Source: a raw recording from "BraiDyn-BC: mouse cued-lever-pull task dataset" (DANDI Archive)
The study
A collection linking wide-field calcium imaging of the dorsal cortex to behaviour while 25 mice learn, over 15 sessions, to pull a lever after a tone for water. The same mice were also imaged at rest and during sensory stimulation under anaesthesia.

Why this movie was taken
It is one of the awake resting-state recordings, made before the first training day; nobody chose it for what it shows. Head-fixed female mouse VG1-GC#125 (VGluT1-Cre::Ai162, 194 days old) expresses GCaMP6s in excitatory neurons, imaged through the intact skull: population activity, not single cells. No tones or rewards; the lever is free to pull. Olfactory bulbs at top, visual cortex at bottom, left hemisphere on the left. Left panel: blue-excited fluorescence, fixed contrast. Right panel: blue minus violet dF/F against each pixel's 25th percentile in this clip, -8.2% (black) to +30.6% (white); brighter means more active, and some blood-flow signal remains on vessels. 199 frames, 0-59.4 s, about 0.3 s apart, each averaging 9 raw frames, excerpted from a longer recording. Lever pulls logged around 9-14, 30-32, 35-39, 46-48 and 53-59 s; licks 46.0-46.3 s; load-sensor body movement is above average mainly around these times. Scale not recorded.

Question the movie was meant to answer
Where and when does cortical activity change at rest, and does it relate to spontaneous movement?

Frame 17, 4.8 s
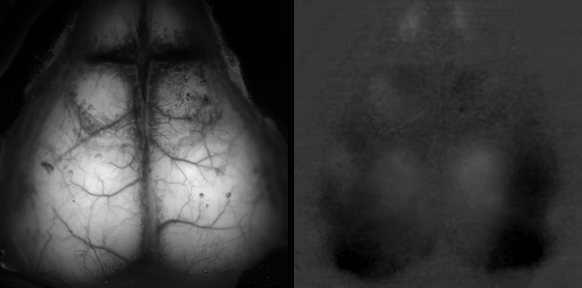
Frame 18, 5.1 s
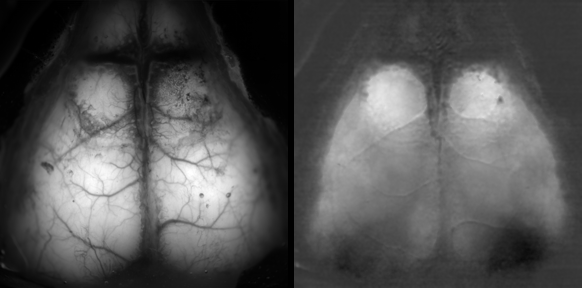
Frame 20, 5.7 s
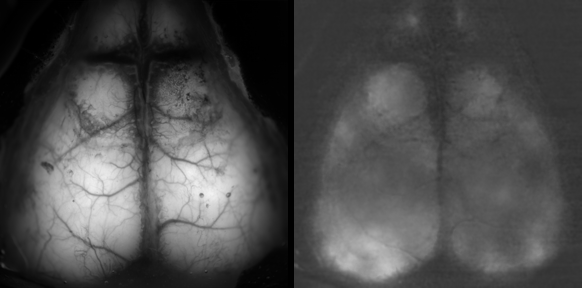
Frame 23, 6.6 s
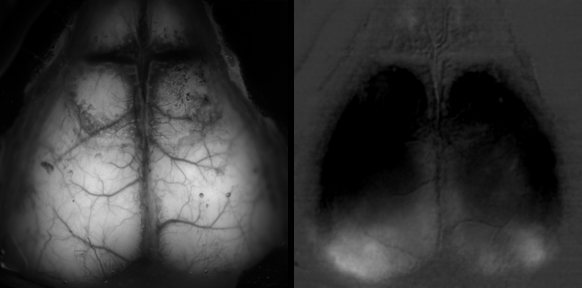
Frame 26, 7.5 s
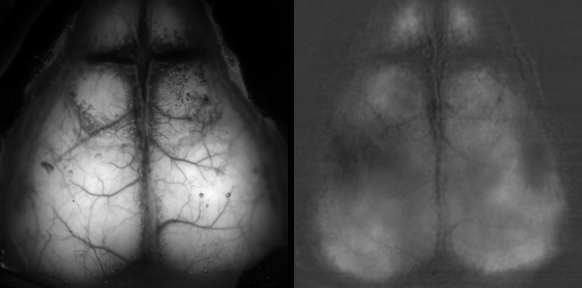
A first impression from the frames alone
Retrosplenial cortex brightens about 1.2-1.8 s after each resting burst, close to its later pulsing interval. Seen: retrosplenial activity appears at 3.3 s after the 1.8-2.1 s burst, at 6.9 s after the 5.4 s peak, and at 20.1 s after the 18.3 s burst. It then pulses near 21.0, 22.4 and 24.0 s, roughly every 1.5 s. Inference: the burst and its trough may reset a slow midline rhythm, or this area may be released from the shared pause first. Only three bursts are available and intervals are coarsely sampled, so coincidence is possible.

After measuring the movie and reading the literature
Midline cortex flickers slowly around resting cortical bursts
In one quiet mouse the back midline cortex brightened 1 to 2 seconds after three of three whole-cortex bursts and then about every 1.5 seconds, but it also brightened before two of them and much of the cortex joined in, so there is no good evidence that the bursts set its timing.

The decisive test, many resting bursts from this mouse's full recording, cannot be run: the clip has three named bursts, chosen because they showed the effect. Measured respiration and the violet frames are also unavailable.

The brightenings themselves are real. Retrosplenial cortex on both sides of the midline is bright 1.2, 1.5 and 1.8 s after 3 of 3 named bursts. Only the first is a separate peak: the second is a step into a plateau that other areas share, and the third a shoulder before a peak at 21.0 s. Peaks at 22.5, 24.0 and 25.5 s follow, the last mainly somatosensory. The hemispheres agree (r=0.97) and raw blue shows the same pulses. A dip over the sinus in 7 of 7 frames, and a reconstructed violet signal with 13% of the corrected SD, argue against blood flow, although that small signal does correlate with the pulses.

The claim that bursts set the timing is not supported. Retrosplenial peaks also precede two of the three bursts by 1.5 and 1.2 s. Across six movies the next peak falls at 1.2-1.8 s after 17 of 36 bursts, against 12.6 expected from shifted traces (p=0.094); the previous peak lies at that distance in 20 of 36. In five other movies (33 bursts) the corrected retrosplenial rise is larger before bursts (p=0.006) than after (p=0.18). A bump 40% as large as the one here would have been found 99% of the time.

Some results favour the first reader. In this clip the post-burst rise passes a shift test (p=0.022) and the pre-burst rise does not. Raw blue in the other movies gives a weak post-burst rise (p=0.035), so a small locked component remains possible. These values are uncorrected for multiple tests.

Early release from a shared pause also lacks support. The retrosplenial trough is clearly shallower than frontal and barrel troughs after two of three bursts, but all three areas pass the same recovery mark in the same 0.3 s frame after 3 of 3. Later pulses are shared by the measured cortical areas, mostly at zero lag, with V1 one frame earlier. Excess slow power occurs in 3 of 5 other movies and is not specific to the midline.

My reading, about 70% likely, is the ordinary slow fluctuation of quiet waking with variable midline weighting. That identity is inferred and its cause untested. The nearest paper opened, PMC10592480, reports strong cortex-wide fluctuations in awake rest. The source paper's passages do not report this finding. What remains new is descriptive: one short run of midline-weighted pulses in one mouse.

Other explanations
1. Burst resets a midline rhythm: about 10%. For: 3 of 3 named brightenings; p=0.022 here; weak raw-blue effect elsewhere. Against: only 1 of the 4 sharp bursts in this clip has its next RSP peak at 1.2-1.8 s, 2 of 4 have the previous peak there. Injecting the main-clip bump at 40% of its size into the other movies would be detected in 99% of tries, at 25% in 72%, at 15% in 40%: a strong common reset is excluded, a weak one is not. V1 also shows the post-burst rise here (p=0.024), so it is not RSP-specific.
2. RSP released first from a shared pause: about 10%. For: shallower RSP trough than M2 and barrel after bursts 1 and 2 (-1.7, -2.2% against -6.7 to -8.1%). Against: after burst 3 RSP is -5.0 and M2 -5.5%; V1 does not undershoot after burst 2. RSP, M2 and barrel pass the same 3% recovery in the same 0.3 s frame in 3 of 3 bursts. RSP has the highest first-recovery score in 1 of 5 other movies. Order within 0.3 s is untestable.
3. Chance alignment of irregular events: about 7% for the train itself. For: pooled timing p=0.094; day-11 train p=0.35; frames 1-24 p=0.064. Against: quiet window 0.65 Hz p=0.001, though selected after viewing.
4. Vascular, sinus or respiratory: about 3%. For: r 0.74 with reconstructed violet. Against: violet SD 13% of corrected, midline dip, pulses in raw blue. Breathing near 2.7 Hz could alias to 0.67 Hz, but 9-frame averaging leaves about 23% (calculation).

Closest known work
Nearest: PMC10592480 (passages opened): strong, bilaterally symmetric fluctuations across cortex in awake quiet rest, possibly thalamocortical or slow-wave-type. Same state and wide-field method, rest rather than movement. Differs: no midline pulse interval or burst lag in passages read. Left as new: only a descriptive run of midline-weighted pulses in one clip.
PMC5648115 (passages opened): 0.4-4 Hz GCaMP6 connectivity with retrosplenial seeds, awake and anaesthetised. Same band and area. Differs: ~1.5 Hz peak under anaesthesia, absent awake; no burst alignment.
PMC11116703 (passages opened): retrosplenial components dominate deep isoflurane and fall towards waking. Differs: anaesthesia.
PMC9876570 (passages opened): awake hippocampal ripples with agranular retrosplenial voltage rise then drop. Same area and state; differs: about 100 ms scale, and no ripples recorded here.
PMC8686110 (passages opened; commentary on Vesuna et al.): ketamine 1-3 Hz posteromedial rhythm. Differs: drug, faster.
PMC12894671 (abstract in search only): 5 Hz retrosplenial and visual oscillation; faster.

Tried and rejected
Processing: the 25th-percentile baseline and display scaling are fixed per pixel or clip and cannot create timing; violet subtraction did not create the pulses, since raw blue has them. Averaging 9 raw frames limits lags to 0.3 s steps. Subtracting or regressing out the cortex mean can make RSP look raised when other areas undershoot, so p=0.022 may partly reflect this. The excerpt gives only three or four sharp bursts.
Rejected: sinus source, repeated frames or saturation, RSP lead or lag to cortex mean (best lag zero frames in 6 of 6 movies), RSP-first recovery, RSP-specific rhythm, strong reset in other movies, with an injection control.
Not possible: full recordings, original violet frames, respiration, LFP.

